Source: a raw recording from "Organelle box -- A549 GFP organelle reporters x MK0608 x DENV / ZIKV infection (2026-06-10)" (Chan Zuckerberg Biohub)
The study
Live A549 human lung adenocarcinoma cells, each well with one GFP organelle marker and one mCherry virus reporter, are imaged with or without dengue or Zika virus, in MK-0608 (an inhibitor of viral genome replication) or its solvent DMSO.

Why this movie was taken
It is one of nine fields of the uninfected, DMSO vehicle control (well 02); fields of a well may overlap. Companion conditions are uninfected with 30 µM MK-0608, and Zika-infected with DMSO or MK-0608. Top left: GFP-G3BP1, a stress granule marker. Top right: label-free phase, one plane. Bottom left: mCherry pAL17, a ZIKV translocation sensor; from general knowledge, such sensors are anchored in the endoplasmic reticulum and move into the nucleus when cut by viral protease. Bottom right: merge, GFP green, mCherry magenta. Spinning-disk confocal, 0.352 µm per pixel. Only four frames, at 0, 6, 12 and 18 h after the first, so cells can move, divide or detach unseen between them. GFP is a maximum projection that may not span the cells' depth. Fluorescence is reduced in size, with gamma 0.7 and fixed contrast; bright parts can saturate. Bleaching, drift and focus are uncorrected.

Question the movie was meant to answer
Without virus or drug, how are G3BP1 and the reporter distributed, and do they or the cells change over 18 h?

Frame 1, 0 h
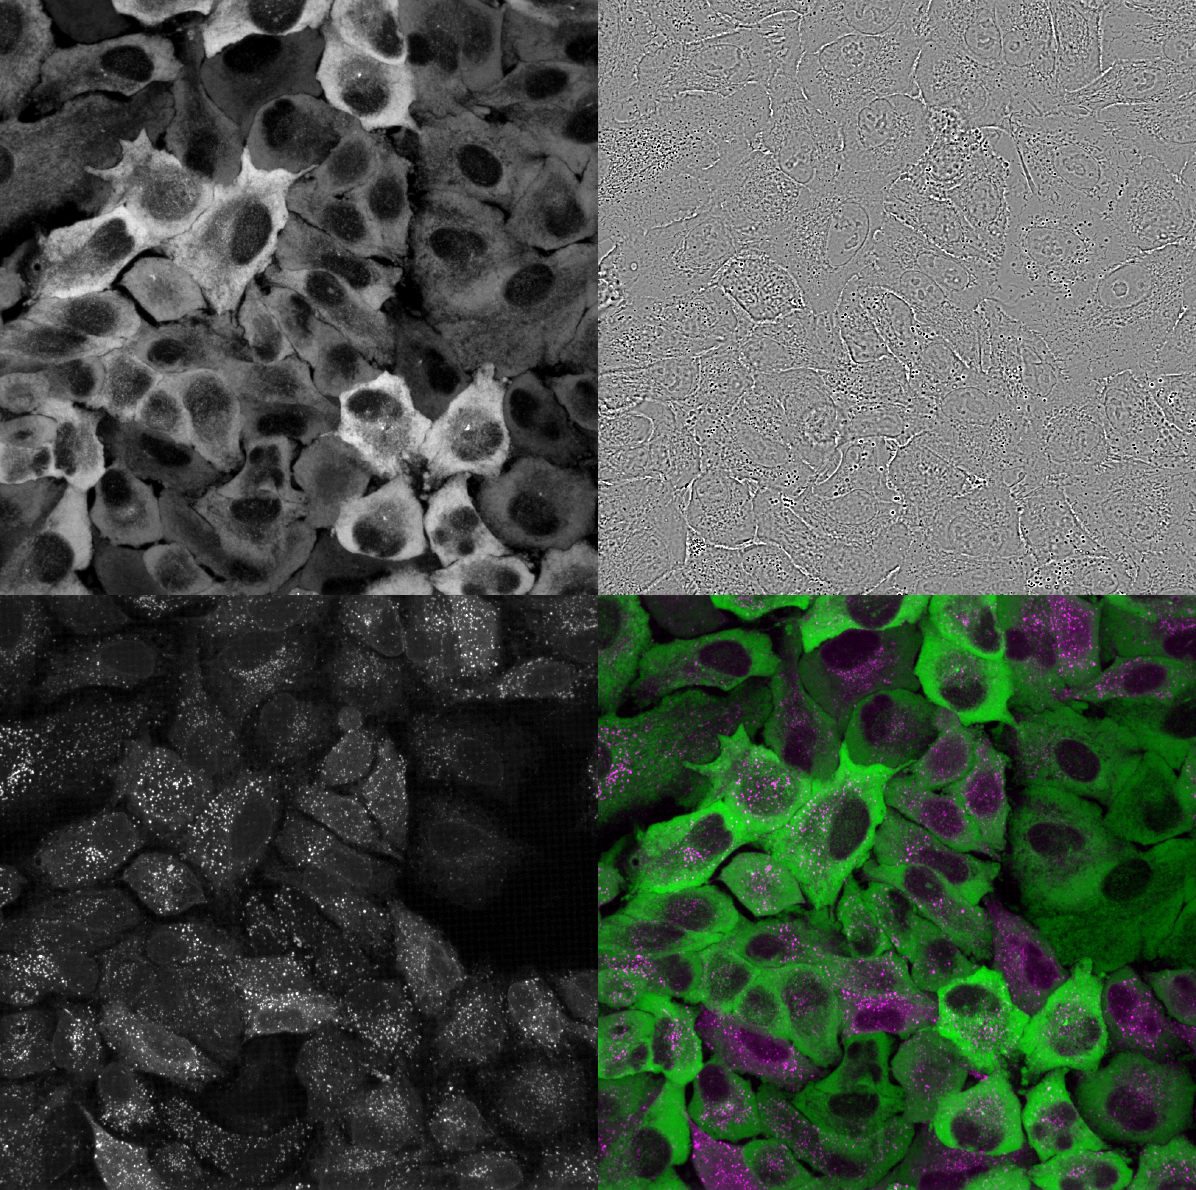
These A549 cells, a lung adenocarcinoma line with alveolar type II features, form a nearly confluent epithelial-like sheet with no virus or drug to provoke them. G3BP1 is an RNA-binding protein that in other work stays soluble until translation stalls, then condenses with released mRNAs into stress granules. The pAL17 sensor should stay tethered to the ER unless viral protease cuts it and frees its mCherry part to enter nuclei. With neither trigger, this well tests whether culture, vehicle and imaging alone disturb either system over 18 h.

The cells look largely unstressed now: G3BP1 fills the cytoplasm smoothly and is mostly kept out of nuclei, at levels that differ widely between neighbours. A few tiny bright foci sit near nuclei, mainly in high expressers. They are too sparse for a typical stress granule response and may reflect overexpression.

The sensor shows weak diffuse signal plus many cytoplasmic puncta rather than a clean ER network. The puncta are probably mCherry that resists breakdown in lysosomes, or aggregates; no organelle marker settles this. Some nuclei carry faint signal but none clearly concentrates it. Several large cells have G3BP1 but almost no sensor, so they could not report cleavage. Phase shows spread cells with intact nuclei, nucleoli and many granules.

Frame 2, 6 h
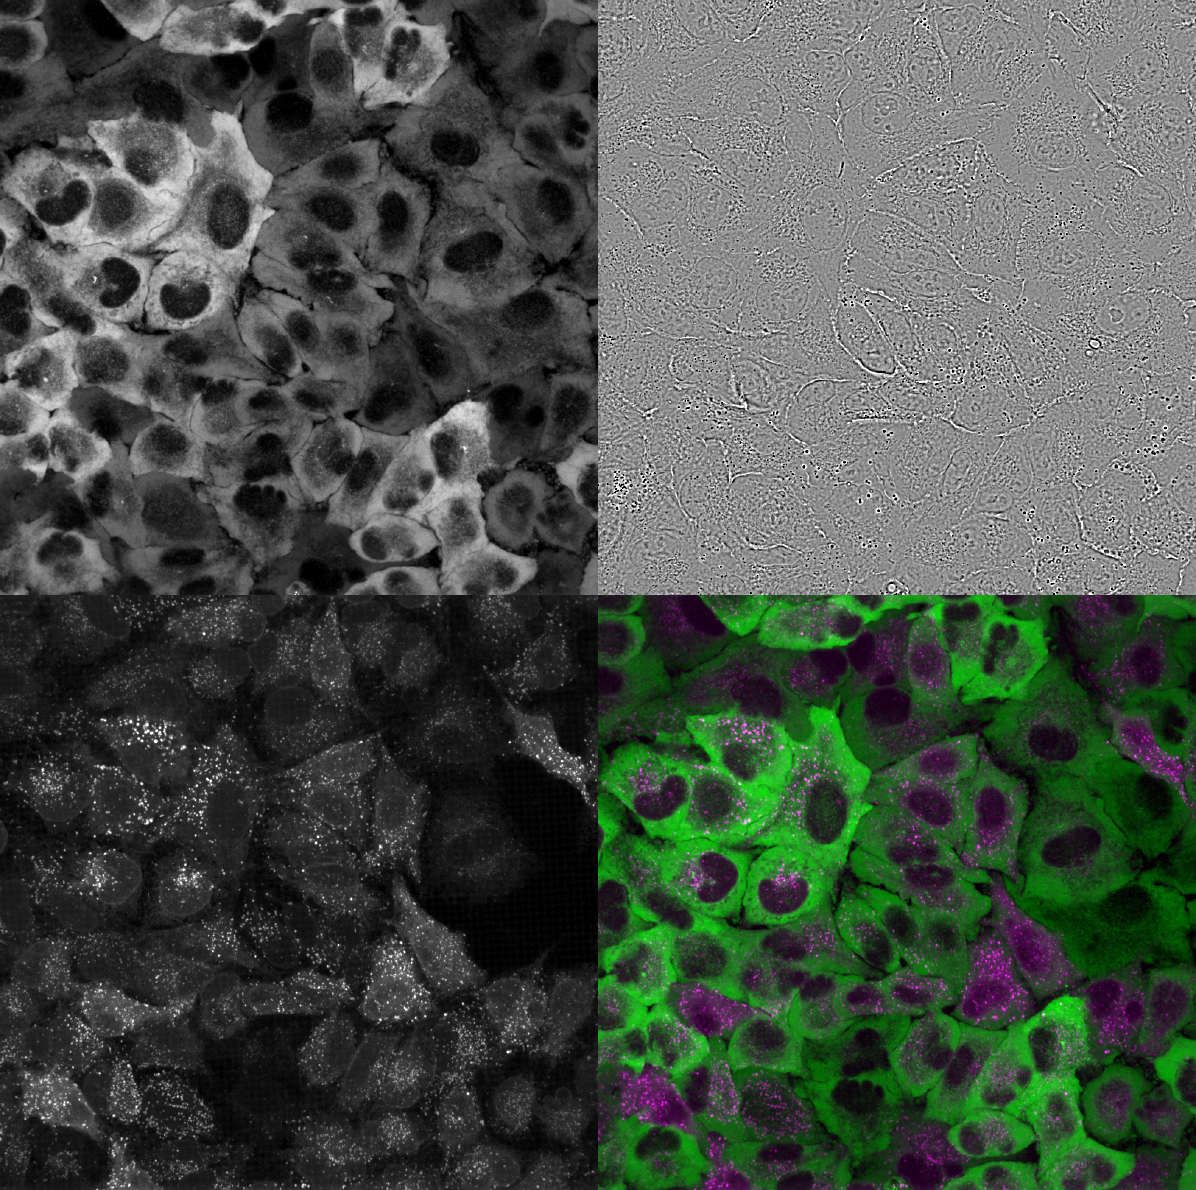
The sheet is growing and remodelling without mounting a stress response. At the lower right, one broad cell with weak G3BP1 and a single nucleus has been replaced by two compact cells touching each other, one with several small nuclear lobes. Their G3BP1 is similarly weak and their size is about half, so division is the likeliest explanation, with chromosomes perhaps unevenly packaged, though no mitosis was caught.

G3BP1 stays diffuse and cytoplasmic, with only a few foci beside nuclei, so six hours of culture, vehicle and imaging have not triggered widespread stress granule assembly.

The cells are also motile. In the high-expressing group at the upper left, one cell has lost its spiky margin while its neighbour keeps angular corners, probably as protrusions extend and retract. The group now has about six members instead of four. Division is plausible, especially for two adjacent rounded cells with kidney-shaped nuclei, but cells may have crawled in.

In that pair, sensor puncta crowd into the hollow of each nucleus. This is where the centrosome and Golgi often sit and where dynein gathers lysosomes, which fits the lysosomal reading without proving it. The sensor still does not concentrate in nuclei, so there is no sign of cleavage. Large cells at the right remain sensor-free or nearly so, consistent with stable differences in expression.

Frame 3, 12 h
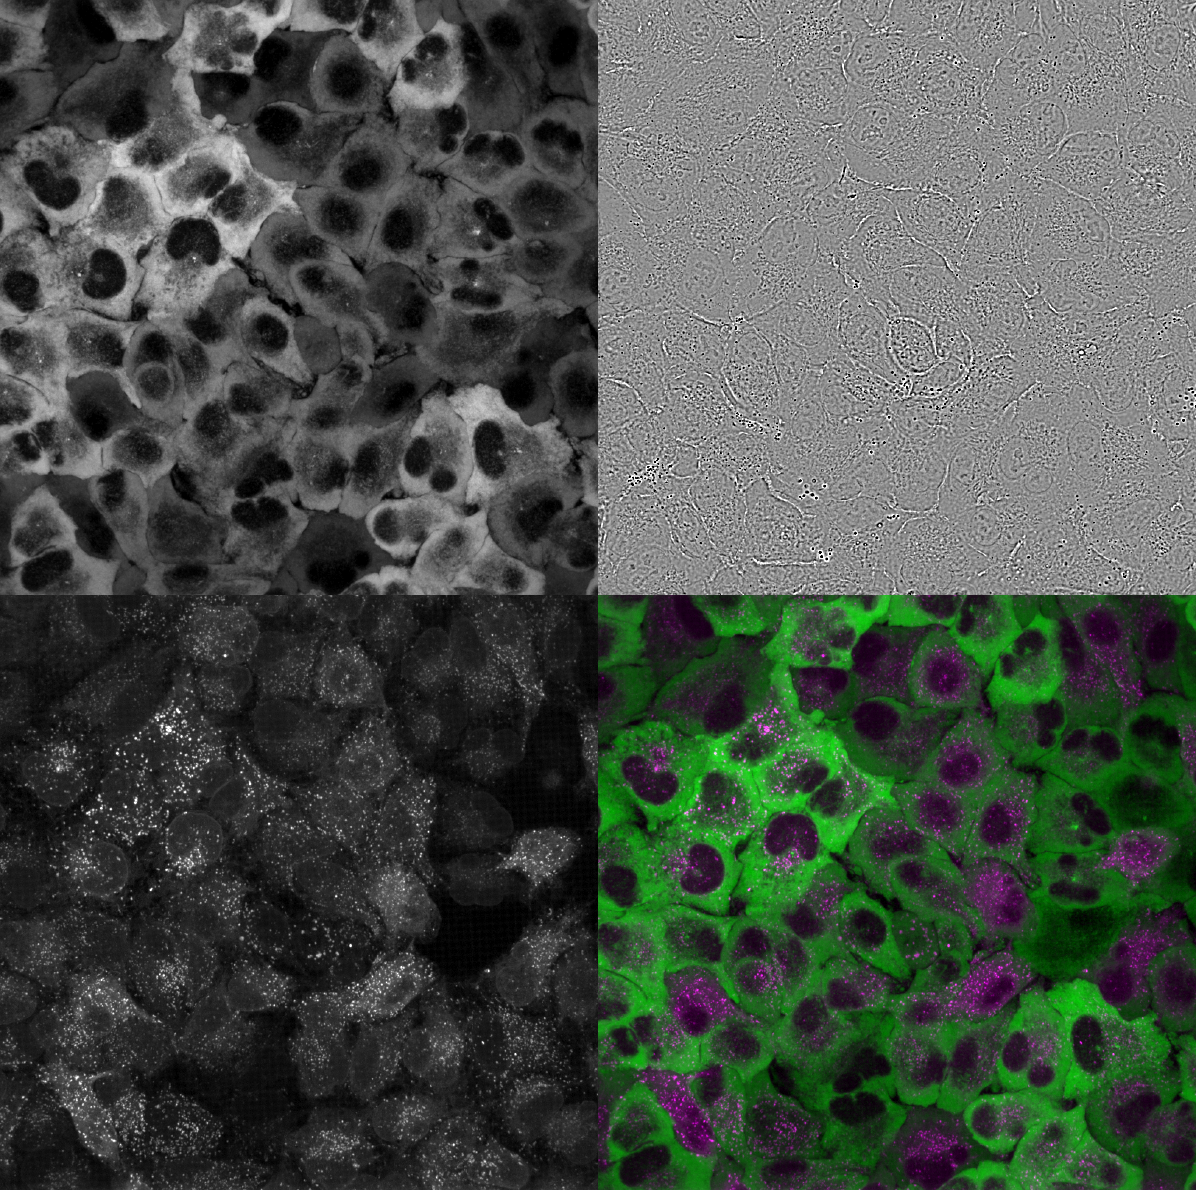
The sheet keeps rearranging, and probably dividing, without stress or sensor activation. At the right, where one large, sensor-poor cell with a single big nucleus lay, two smaller sensor-poor cells now face each other across a boundary, each with a fragmented nucleus. Division with chromosome missegregation is the likeliest explanation, since A549 is aneuploid, but six hours passed unseen and neighbours could have moved in. Both cells still carry weak diffuse sensor, as the earlier cell did, so they are low expressers rather than sensor-free. A compact sensor-rich cell has pushed in beside them, its tip pointing at their shared border.

In the middle, one cell has rounded up with a sharp phase edge and no clear nucleus, so it is possibly in mitosis. The kidney-nucleus pair has probably flattened and spread. In one of them the nuclear hollow now faces the opposite way, and the sensor puncta still gather there, suggesting that nucleus and organelle cluster reorient together.

G3BP1 stays diffuse in the cytoplasm. Single foci sit in that hollow and beside the fragmented nuclei, a pericentrosomal-looking site that fits local aggregates better than the many scattered granules of arsenite-type stress. The sensor remains punctate, with no convincing nuclear accumulation.

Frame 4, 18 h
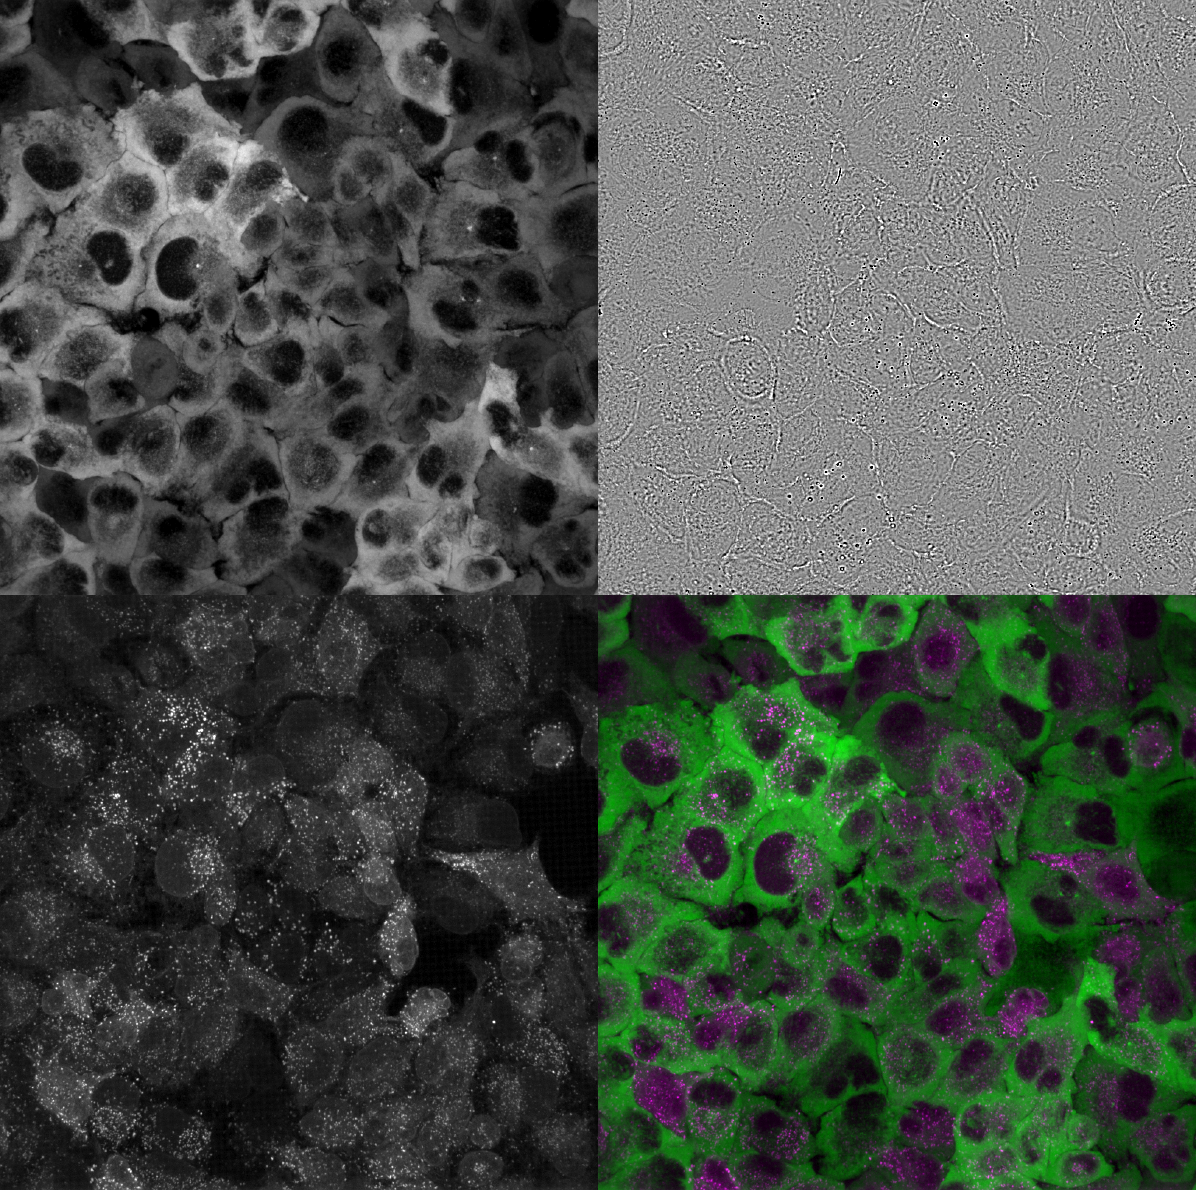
Without virus or drug, the sheet becomes more crowded while both reporters stay at baseline. In the middle, more and smaller nuclei now pack together and cell edges overlap in phase, probably through division plus inward crawling. One rounded cell to the left of this crowd is probably caught in mitosis: it has a sharp phase edge and no nucleus, only a narrow central band that excludes G3BP1, as condensed chromosomes would, and its sensor puncta lie around a clear centre. Its G3BP1 stays smooth.

A broad high expresser at the lower right has narrowed, as if squeezed or retracting. The sensor-rich cell beside the two sensor-poor cells has spread and now sends a long process along their border.

In one cell of the kidney-nucleus pair, the hollow has turned about a quarter turn, and a single G3BP1 focus and the sensor puncta still lie in it. That strengthens the centrosomal reading and argues against a passing stress granule, although the focus need not be the same one. The irregular nuclei at the right persist with their foci, so those cells have survived at least six hours with the abnormality.

G3BP1 remains diffuse. Several nuclei show a thin sensor rim, as expected if the sensor lies in the nuclear envelope, which is continuous with the ER. The faint signal across some nuclei may be ER above and below them. Typical nuclei are no brighter than the cytoplasm around them, the background that infected wells must exceed.

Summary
These uninfected A549 cells form a motile epithelial-like sheet that kept remodelling while both reporters stayed near baseline. In other work, G3BP1 promotes stress granules when mRNAs leave polysomes [PMC10824102]. Here it filled the cytoplasm smoothly from 0 to 18 h, with only sparse foci. The sensor should stay ER-tethered unless viral protease cuts it, as in a related reporter [PMC9640912], but it appeared mainly as cytoplasmic puncta over weak diffuse signal, with thin rims around some nuclei.

By 6 h, two compact cells, one with a fragmented nucleus, had replaced one broad cell at the lower right, probably by division, and a pair of high G3BP1 expressers showed kidney-shaped nuclei with sensor puncta in the hollows. By 12 h, two cells with fragmented nuclei occupied the place of one large sensor-poor cell, probably after a faulty division. By 18 h, smaller nuclei crowded the middle of the sheet, and a sensor-rich cell had extended a process between sensor-poor ones. One rounded cell at 18 h was probably in mitosis. Division and inward crawling could both contribute to crowding, but the same cells cannot always be followed across six-hour gaps.

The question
The movie answers this partly. All four frames show G3BP1 diffuse, cytoplasmic and very uneven between cells, without widespread stress granules. The sensor stays mostly punctate; some nuclei carry faint signal, but a typical nucleus is no brighter than the cytoplasm around it and this does not rise over 18 h. Both reporters can respond: in a companion Zika-infected field without drug, many cells had bright G3BP1 granules and sensor-filled nuclei by 12 h. The uninfected cells do change: they move, reshape, probably divide and crowd, most clearly between 0 and 18 h.

Four frames cannot exclude granules that formed and dissolved between them. Bleaching and a slight softening of detail limit judgement of slow intensity change, and signal above or below a nucleus can mimic nuclear sensor. This field cannot show what MK-0608 does, and without untreated cells nothing here shows whether vehicle itself has an effect.

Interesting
1. Sensor puncta stay in the nuclear hollow of one cell as the hollow's orientation changes (6 to 18 h), and a single G3BP1 focus lies there at 12 and 18 h. It may be an aggregate near the centrosome, with lysosomes gathered there; mCherry is known to stay fluorescent in lysosomes [PMC3931630]. Confidence is moderate for the site, low for identity. Pericentrin and LAMP1 staining, nocodazole, and cycloheximide (which opposes canonical stress granules) would test this.

2. Lobed or fragmented nuclei are present at 0 h and seem more conspicuous later. Chromosome missegregation could explain those that appear in probable daughters at the right. In a sensor-free cell near the lower middle, apparently the same cell throughout, an oval nucleus became scalloped between 0 and 6 h and stayed so, so lobing may also arise without division, perhaps through crowding or light exposure. Confidence is moderate that the shapes are real, low that they increase overall. Imaging a DNA dye every few minutes, with unilluminated control wells, would test this.

3. A few cells remain sensor-free while expressing G3BP1, including two neighbours with lobed nuclei near the lower middle in all four frames. The putative daughters at the right are different: they carry weak sensor, like the cell they replaced. This suggests stable low expression in some cells and loss or silencing of the sensor in others, which would be blind to cleavage. The sensor-dark area at the right shrinks as sensor-bearing cells move in. Confidence is moderate for persistence, low for mechanism. Sorting and regrowing dark cells, then measuring sensor DNA and RNA, would separate loss from silencing.

